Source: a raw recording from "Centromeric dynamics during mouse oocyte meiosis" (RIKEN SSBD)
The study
A collection of confocal time-lapses of mouse oocytes in meiosis, on SUMO, PIAS ligases, Sgo2 and PP2A at centromeres, and on centromeric cohesion.

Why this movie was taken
It is one of several recordings of oocytes expressing mNeonGreen-PIAS1(dn)-CENP-C, in which the dominant-negative C350S form of the SUMO ligase PIAS1 is fused to the centromere protein CENP-C. Other recordings show mNeonGreen-CENP-C without PIAS1(dn), presumably for comparison. Left panel: green is the fusion, magenta is H2B-mCherry (chromosomes), as a maximum projection of 10 planes 2.7 µm apart, so depth is lost. Right panel: transmitted light, middle plane only. The field is 30 µm wide. There are 58 frames about 15 min apart, from 0 to 857.7 min; 7 are missing and black. The stage at the first frame is not recorded. Jumps of the whole field are probably the microscope re-centring. Images are smoothed (gamma 0.8), with one fixed contrast per channel for this movie alone, so a weak channel may show mostly background; bleaching is uncorrected. It was not chosen for what it shows and may be uneventful.

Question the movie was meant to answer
In an oocyte expressing this fusion, how do the chromosomes and the green signal behave over time, and where, if anywhere, is green signal detectable?

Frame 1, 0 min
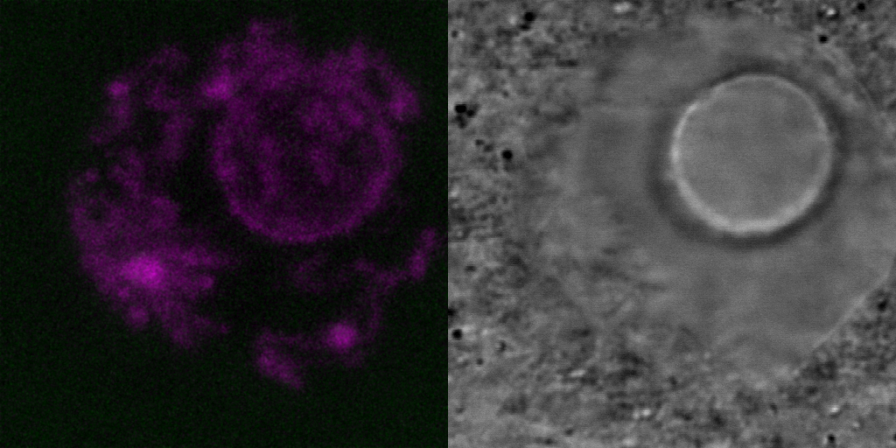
This is a mouse oocyte still in prophase I arrest, its germinal vesicle intact: transmitted light shows a smooth nucleus with a faint boundary against granular cytoplasm, holding one nucleolus about 10 µm wide. H2B-mCherry marks decondensed chromatin, in patches through the nucleus and a thin rim around the nucleolus. Such a rim is known from fully grown oocytes that are quieting transcription, though so much chromatin lies away from it that I would call it only partly surrounded. The brightest clumps are probably chromocentres, where pericentromeric heterochromatin gathers.

In other work, low cyclin B–CDK1 activity holds this arrest. Once CDK1 rises, the envelope breaks down, chromosomes condense into bivalents, a spindle aligns them, and separase cuts arm cohesin at anaphase I, while Sgo2–PP2A protects centromeric cohesion until meiosis II.

CENP-C sits in the inner kinetochore, so the fusion should carry a catalytically impaired SUMO ligase to centromeres, probably competing with endogenous PIAS and lowering local SUMOylation. The experiment asks whether chromosome behaviour then changes.

No mNeonGreen foci stand out on the chromatin, chromocentres included. A faint mNeonGreen haze fills the cytoplasm and is weaker in the nucleus, so some fusion may already exist outside it, although autofluorescence could look alike. In a companion oocyte, CENP-C without PIAS1(dn) already marks centromeres at this stage; here the fusion is scarce or kept out of the nucleus, and its centromeric targeting is not yet shown.

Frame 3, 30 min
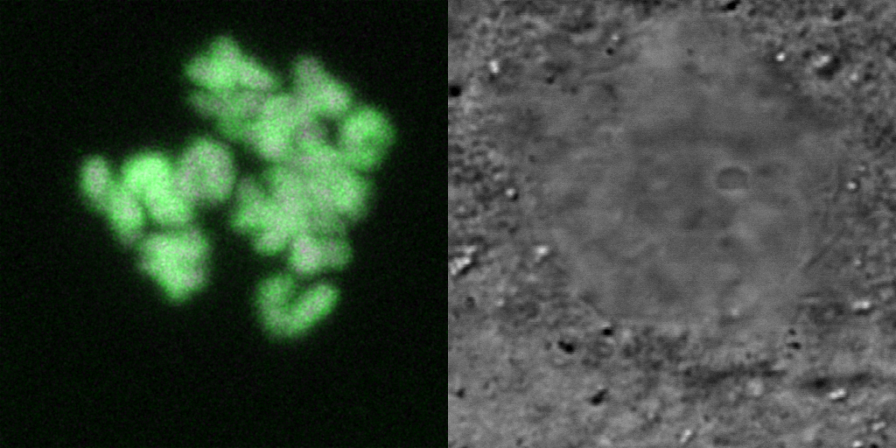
The oocyte has left prophase arrest and entered meiosis I. The large nucleolus is gone, leaving at most a small remnant about 2 µm across. The nuclear boundary has lost its sharpness, although organelles have not yet filled the clear area, so germinal vesicle breakdown is probably very recent. Diffuse chromatin has condensed into thick, separate bodies, probably bivalents, some bent or curled. They lie scattered in loose groups with no plate, as expected before a spindle gathers them. Rising CDK1 activity probably drives all this; the missing frame hides the order.

mNeonGreen signal now covers whole chromosomes instead of marking centromeric foci. H2B-mCherry bleed-through does not explain it, because H2B-bright chromocentres gave no such signal at 0 min, and a brighter exposure is unlikely, because the cytoplasmic background has not changed. Loss of the nuclear envelope probably lets a cytoplasmic pool of fusion reach the chromatin. A companion oocyte expressing CENP-C without PIAS1(dn) carries a similar coat around breakdown, so the coat does not require the ligase part of the fusion. Centromeric targeting is still unproven.

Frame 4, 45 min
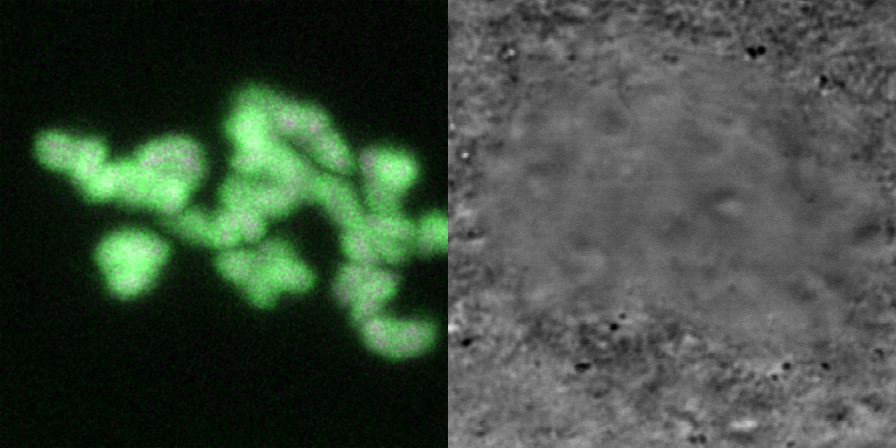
The bivalents are loosening from their clumps and spreading through the former nuclear space. The chromosome set now spans at least 27 µm, up from about 21 µm, with one body cut off by the field edge. More bent, elongated bodies can be told apart, though many still touch or overlap. In other mouse oocytes, chromosomes individualize and move outward on a growing microtubule mass soon after envelope breakdown. That probably applies here, but microtubules are unlabelled and rotation of the set could also widen a projection.

The nuclear remnant is still largely free of organelles, but its margin is more irregular, supporting recent breakdown. The small nucleolar remnant is no longer distinct in this plane.

Green signal still coats whole chromosomes, so it was not a one-frame flash. Some regions look greener than others, slightly against pure H2B-mCherry bleed-through, but these are broad patches in overlapping chromatin, not paired centromeric foci.

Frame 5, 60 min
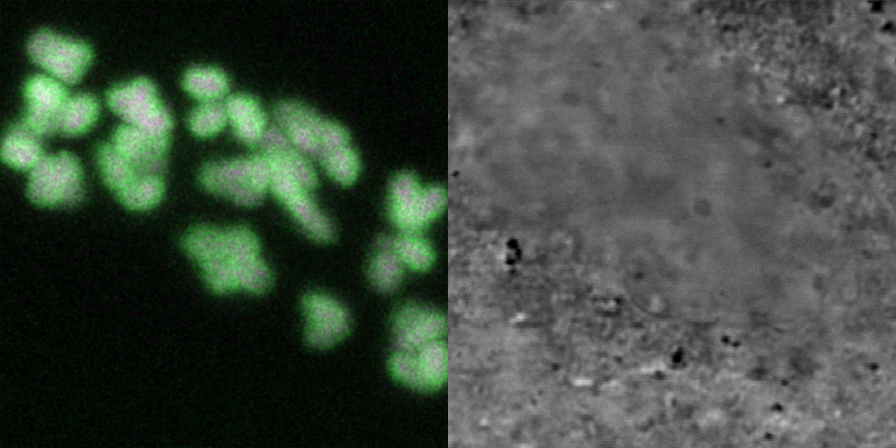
The bivalents are separating into individual chromosomes and becoming more compact, as expected in early prometaphase I. The joined chains of 15 minutes ago have largely resolved into short bodies, many 2–4 µm across, with a few still elongated, touching or overlapping. Condensin-driven compaction is a likely contributor. Dispersal also continues: the set now spans at least 30 µm and is cut off at two edges, so not all 20 expected bivalents can be counted. Growing microtubules probably push it outward, though turning of the set could add to the change.

There is no plate or clear belt yet. The region around the chromosomes remains poor in organelles, so cytoplasm mixes in slowly after breakdown.

The green signal still follows whole chromosomes, but is weaker relative to H2B-mCherry, with greener edges around paler cores. Loss of fusion, bleaching or less overlap could explain the dimming. The edges might mean surface enrichment, but the display contrast could create them too. No paired centromeric foci appear.

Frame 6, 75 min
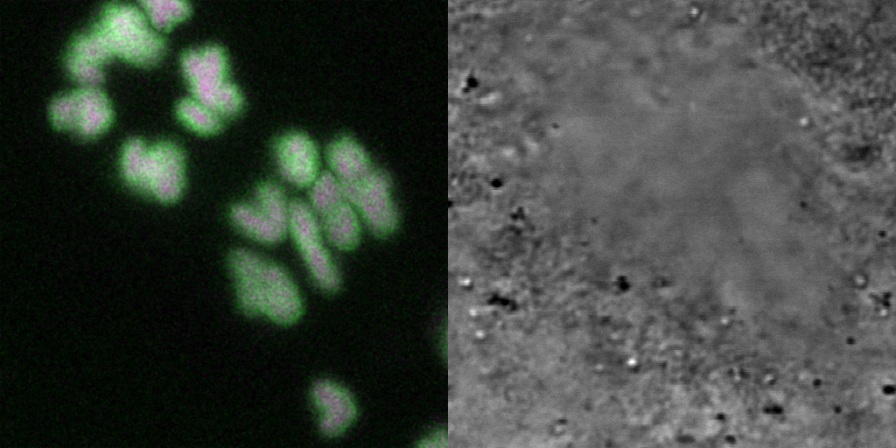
Prometaphase I bivalents continue to separate, and some are now beginning to share an orientation. In the group nearest the middle of the set, four or five oblong bodies lie roughly parallel, the slimmest about 6–7 µm long and 2 µm wide; at 60 min several of these overlapped. In other mouse oocytes, microtubules and early kinetochore contacts turn bivalents before stable biorientation. That probably contributes here, but parallel axes alone do not show that homologues are under tension from opposite poles.

The rest of the set stays scattered, with gaps between small clusters and no belt or plate. Parts have left the field, so neither total spread nor number can be measured. The organelle-poor region persists, with cytoplasm still excluded from much of the former nucleus.

The fusion's signal keeps weakening relative to H2B-mCherry, by about a third since 45 min, but it still covers whole chromosomes and is strongest over their cores. It also reaches slightly farther out than H2B, which makes the rims stand out where the two overlap. A diffuse chromosome-bound pool may be declining, although bleaching remains possible. No paired centromeric foci are resolved, including at the ends of the separated rods.

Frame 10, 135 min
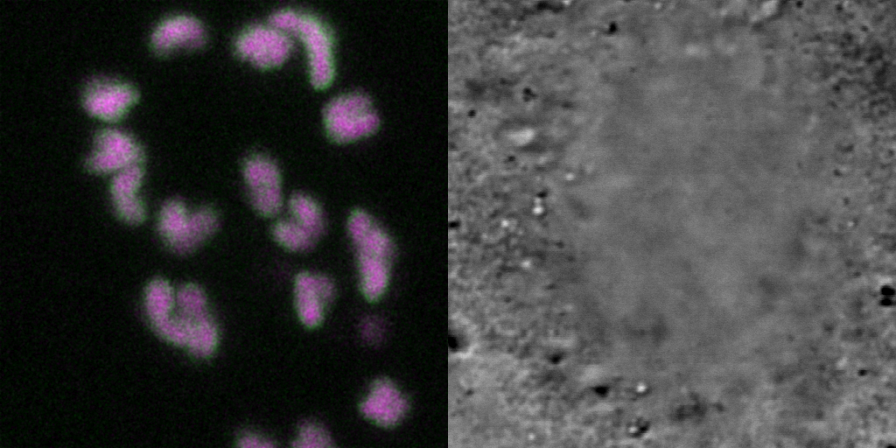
The oocyte remains in prometaphase I, with its bivalents fully dispersed and no plate. The parallel group has broken up: two slim rods still shared an axis at 105 min, but by 135 min the bodies are V-shaped, curved or compact and point in many directions. The shared orientation I noted at 75 min was therefore temporary, not the start of stable alignment. The spread of the visible set is level from 105 to 135 min, so outward movement has probably run its course, although chromosomes cut off by the field edge leave this uncertain.

About ten bodies now loosely surround a chromosome-free space, roughly 16 by 13 µm from outer body to outer body. In other mouse oocytes, bivalents move to the surface of a growing microtubule ball, with unstable kinetochore attachments for hours. That is probably happening here, though this flattened view cannot separate a ring from a shell. The organelle-poor region persists.

The fusion's coat has kept fading, to roughly a third of its 45 min level relative to H2B-mCherry, yet it still covers whole chromosomes. Because H2B stays bright, bleed-through cannot explain the earlier coating. Release of chromosome-bound fusion as CDK1 activity climbs, or mNeonGreen bleaching, could explain the fall. No paired centromeric foci are visible.

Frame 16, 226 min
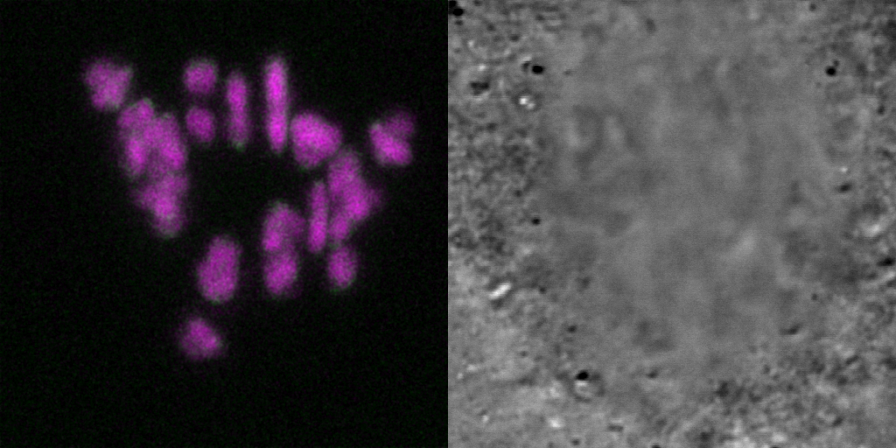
The bivalents have reversed their dispersal and are gathering inward as a loose ring, a step toward congression in prometaphase I. They were still widely scattered at 150 min, but by 181 min most already bordered a chromosome-free core, and the set then tightened steadily, its mean radius falling by about a quarter by 226 min, when it spanned about 22 by 20 µm. A few stragglers remain, with no compact plate.

Several bivalents are now slim rods about 5–6 µm long, and near-parallel rods persist from 211 to 226 min. Other mouse oocytes form a similar prometaphase belt at the rim of the future spindle equator before spindle elongation stretches the bivalents [PMC12457643]. This ring is probably that belt seen obliquely, with the rods stretched along the spindle axis. Two compact bodies about 3 µm apart might be the homologues of one stretched bivalent, but could be separate bivalents.

So far, the fusion has not prevented this gathering. The fusion's coat has faded to about a seventh of its peak relative to H2B-mCherry, but it still lies over whole chromosomes, well above background. Scattered brighter specks are only just distinguishable from noise, so centromeric targeting remains unproven; bleaching and release of fusion remain indistinguishable.

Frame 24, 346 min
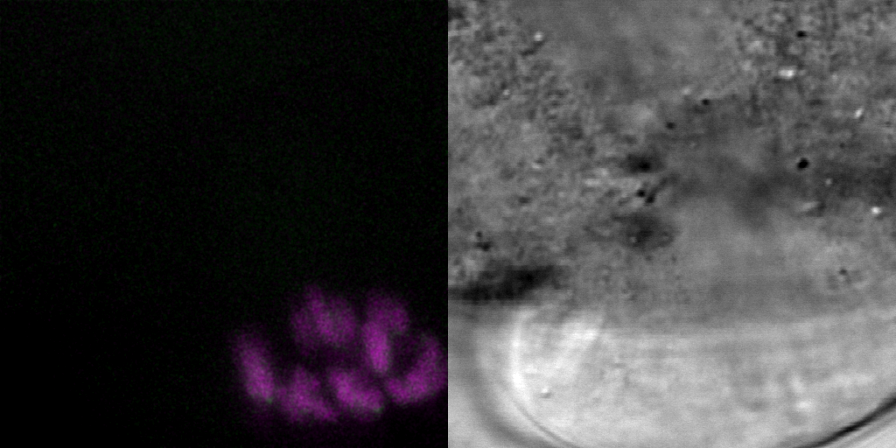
The oocyte has passed from prometaphase to probable anaphase I, apparently without a tight metaphase plate. The ring's open centre had shrunk to a few µm by 241 min, and by 301 min most bivalents lay parallel in a ragged belt, consistent with biorientation and growing tension.

At 331 min some rods reached 10–11 µm, and small separate bodies lay toward both ends of a fibrous, organelle-poor spindle region. Separase has probably begun cutting arm cohesin, freeing homologues unevenly, though poor alignment or end-to-end overlap could contribute. By 346 min one group of short bodies sits in a bulging, organelle-poor cap beneath the cortex, probably a forming first polar body. Its sister set is not in view and closure is not shown. Anaphase comes about five hours after breakdown; a companion oocyte with CENP-C alone took roughly six hours or more, with an equally ragged belt, so neither the timing nor the loose plate alone shows weak checkpoint control.

The fusion's remaining signal is becoming polarised. From 241 to 331 min it is 1.3–1.5 times stronger along the pole-facing ends of the bivalents than along their sides, and the bias turns with the spindle axis, while H2B-mCherry shows none. Mouse centromeres lie at those ends, so a weak centromeric pool is probable, although single foci barely exceed noise and are far dimmer than in companion oocytes.

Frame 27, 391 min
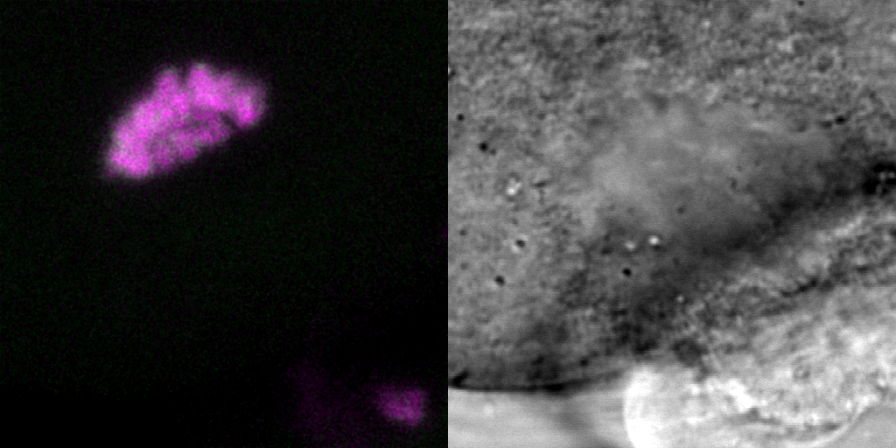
The oocyte has completed anaphase I and is extruding its first polar body. By 361 min the sister set missing at 346 min was visible inside the oocyte, at least 25 µm from the polar body's set, with a dark furrow or cell boundary between them. No chromosome lags in the visible gap, so the uneven release at 331 min left no obvious bridge. Separase has probably cut arm cohesin throughout, though cropping prevents a count and midbody abscission cannot be judged. The polar body's set formed an open ring before mostly leaving view.

The retained chromosomes have gathered into a lobed, curved band about 11 by 5 µm, beside an organelle-poor zone facing the polar body, probably spindle remnant or a rebuilding spindle. Individual chromosomes cannot be told apart, about an hour after anaphase onset. This fits the brief interkinesis of other mouse oocytes, when chromosomes partly decondense before prometaphase II [PMC6680117].

The fusion's coat has returned to the chromosomes. On the retained set mNeonGreen rose about 3.5-fold between 331 and 391 min and more than doubled relative to H2B-mCherry, so tight packing explains only part of the rise. Simple bleaching therefore cannot explain the earlier fading. The fusion probably binds chromatin again as CDK1 activity drops at anaphase. A companion oocyte with CENP-C alone shows the same return, so it does not depend on PIAS1(dn). No centromeric foci stand out within the coat.

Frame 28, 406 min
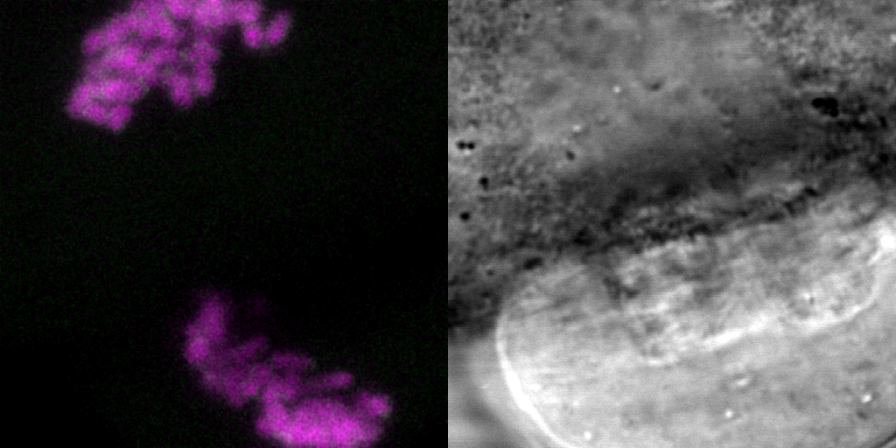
The oocyte is leaving anaphase behind, and its retained chromosomes are loosening into distinct bodies, probably as they enter prometaphase II. The compact band of 391 min has become a clumpy set at least 15 by 9 µm, cut off by the field edge, with short chromosomes and gaps now resolvable. Renewed microtubule pushing, with CDK1 activity rising again, probably spreads the chromosomes. Turning of the band could add width but less readily explains the new separations. No metaphase II plate has formed.

The polar body is back in view, mostly because the field shifted. It is rounded, at least about 25 µm across and separated from the oocyte by a dark boundary, so cytokinesis looks well advanced. Its chromosomes form a curved, irregular group about 14 by 10 µm, still condensed. No chromatin spans the roughly 12 µm gap, supporting clean homologue separation, although chromosome number and sister cohesion cannot be judged.

The fusion's coat is leaving the retained chromosomes again, down by about a quarter relative to H2B-mCherry in 15 minutes as they individualize, which fits release when CDK1 activity recovers. The polar body's set carries less. Neither set shows convincing centromeric foci.

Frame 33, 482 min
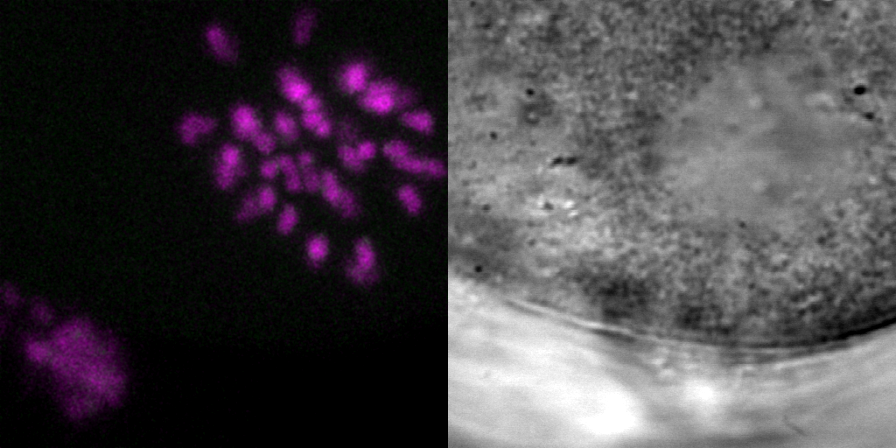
The retained chromosomes have scattered into prometaphase II-like disorder, and some may be single chromatids. The clump at 406 min broke apart over the next hour into a loose, roughly radial set, which now spans at least 18 µm in and around an organelle-poor zone, probably the spindle. No side-on plate is visible, though an end-on plate with outliers could look similar.

About 25–30 small bodies can be told apart, against 20 expected dyads, and a few may lie outside the field. Some sit in close pairs, so they could be two arms of one dyad. However, the meiosis II chromosomes of a companion oocyte with CENP-C alone resolve into only about 20 larger bodies, so the excess here raises the possibility of lost centromeric cohesion, perhaps through weakened Sgo2–PP2A protection.

The polar body's chromosomes passed through an open ring and separate groups before becoming a blurred mass about 7 µm wide, suggesting clumping or defocus. A smooth, continuous oocyte cortex supports advanced cytokinesis.

The fusion's coat has fallen back to less than half its 406 min level relative to H2B-mCherry on the retained chromosomes and is faint on both sets, completing its brief return around anaphase. Neither set shows convincing centromeric foci.

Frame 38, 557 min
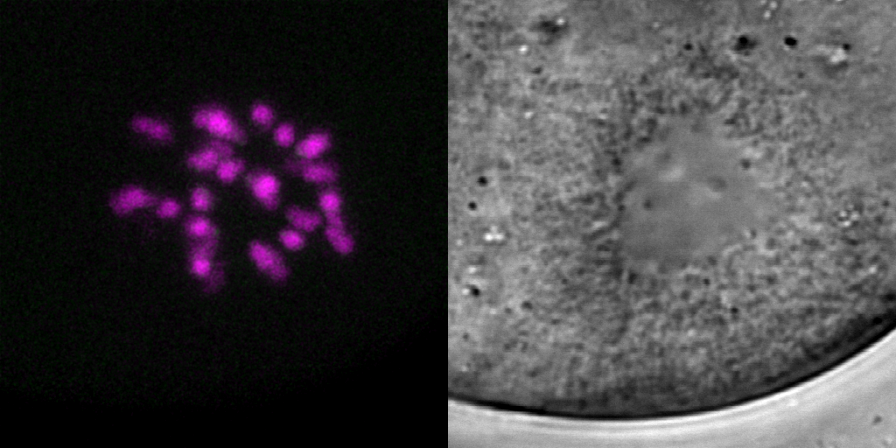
The retained chromosomes are drawing together around the probable meiosis II spindle but still have not formed a plate. They stayed scattered over about 18 by 18 µm through 527 min, then occupied about 17 by 13 µm by 557 min. Most now border an organelle-poor zone about 11 by 10 µm, with one near its centre and a few outliers beyond it. This is probably prometaphase II congression around a spindle seen obliquely or end-on, although tilt could also narrow the projection. More than three hours after anaphase I, alignment seems slow: other mouse oocytes congress in about 70 minutes once prometaphase II begins [PMC6680117].

Only about 20 bodies can now be told apart, the number expected for intact dyads. That is weak evidence against separated chromatids, because the chromosomes together cover about 15% less area than at 527 min, so some probably overlap or lie outside the imaged depth, and most bodies remain smaller than the dyads of a companion oocyte with CENP-C alone. Sister cohesion is unresolved. No second anaphase has occurred.

The polar body's chromosomes became a denser clump before the field shift removed them. Only a faint trace of mNeonGreen remains on the oocyte's chromosomes, without centromeric foci.

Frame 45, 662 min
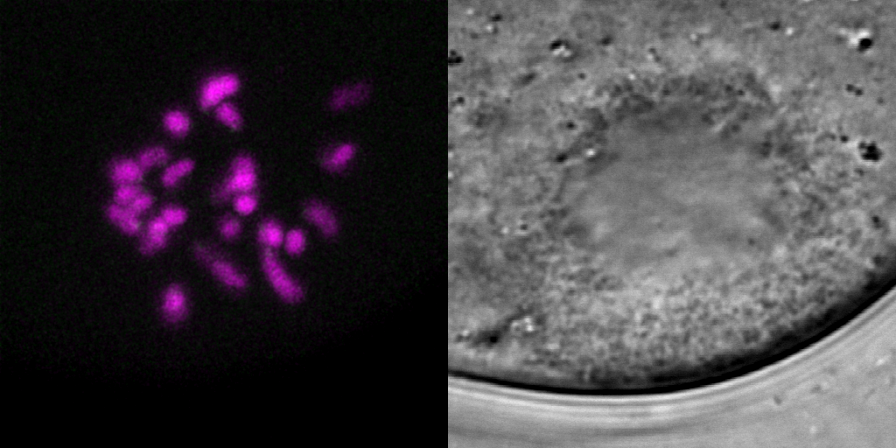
The meiosis II chromosomes have failed to congress: they remain in prometaphase II-like disorder about five hours after anaphase I, well beyond the time other mouse oocytes usually need to build a metaphase II plate. The gathering I described at 557 min was temporary, as the set widened again by 572 min, kept rearranging, and now spans about 18 by 17 µm.

The organelle-poor zone, probably the spindle, lengthened from about 10 to 14 µm, mainly after 602 min, by growth or by turning into view. Chromosomes crowd one end and lie scattered along and beyond it, which argues against an end-on plate.

I count about 22–26 bodies at 632 and 662 min, so some separated chromatids are again possible; these cannot biorient, which could explain the disorder. However, V-shaped bodies at 572 and 602 min fit dyads still joined at their centromeres, so cohesion loss is probably partial, if present.

No anaphase II or lasting centromeric mNeonGreen foci appear; faint green at some tips is near background.

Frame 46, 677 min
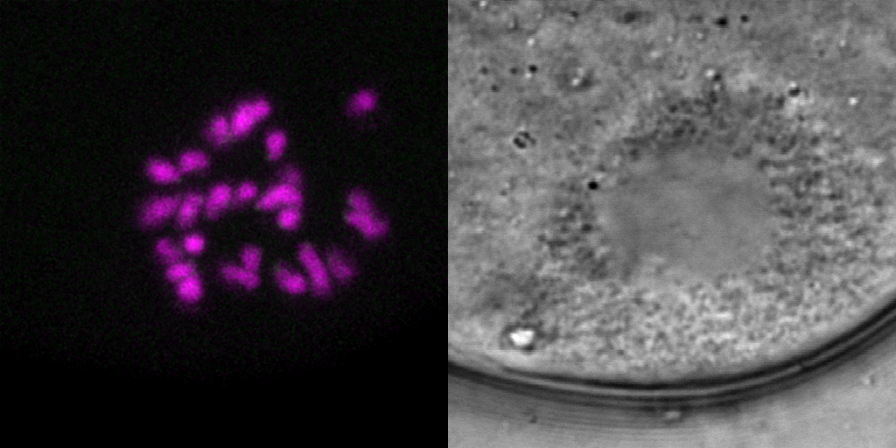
The meiosis II chromosomes are still rearranging without congressing, so the oocyte remains in prometaphase II-like disorder. The crowd at one end of the spindle region has opened into smaller groups within 15 minutes. About five short bodies now form a loose row some 10 µm long across the organelle-poor zone, but others lie along its margins and at least two sit beyond it, so this is not a plate. Microtubule-driven movements with unstable kinetochore attachments probably continue, although turning of the spindle would also reshuffle a projection.

The organelle-poor zone now looks rounder, about 12 by 9 µm, so the lengthening I noted at 662 min was not sustained in this plane; tilt or focus could explain both changes.

I count roughly 22–25 bodies. Several are V-shaped or closely paired, fitting dyads still joined at their centromeres, though touching chromosomes could look alike, and some separated chromatids remain possible. No anaphase II has begun, and no centromeric mNeonGreen foci appear.

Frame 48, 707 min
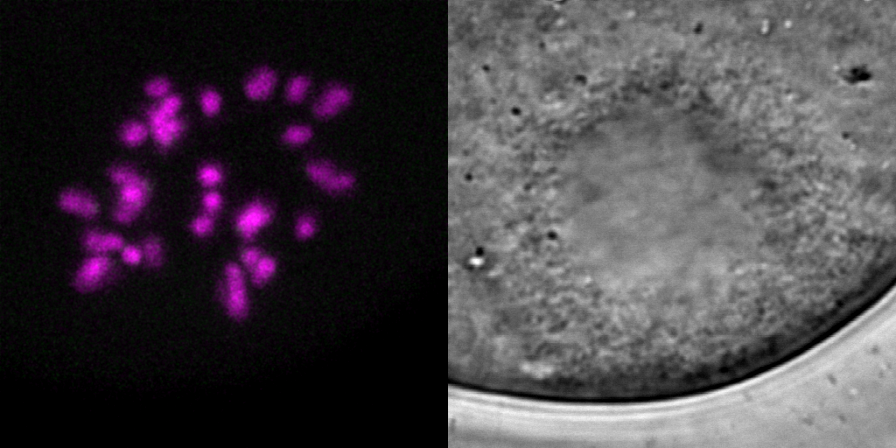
The meiosis II chromosomes have scattered again, so this oocyte still cannot hold them in a plate. The loose row at 677 min broke up. By 692 min several bodies had lined up in a curved file about 9 µm long along one side of the spindle region while others spread away from it, widening the set to about 22 by 16.5 µm from 17 by 14.5 µm. By 707 min the file too had split into separate groups, with the set still about 20 by 17 µm and chromosomes in, around and beyond an organelle-poor zone of about 12 µm. Unstable or uncorrected kinetochore attachments probably keep shuffling them, although spindle rotation would also alter the projection.

I count about 25–28 bodies, many small, round and isolated, including three in a row within the zone. This modestly strengthens the case for some separated chromatids, but dyads seen end-on or resolved as two arms could look alike. The bodies scatter in all directions rather than into two opposed sets, so this is not an orderly anaphase II. No centromeric mNeonGreen foci appear.

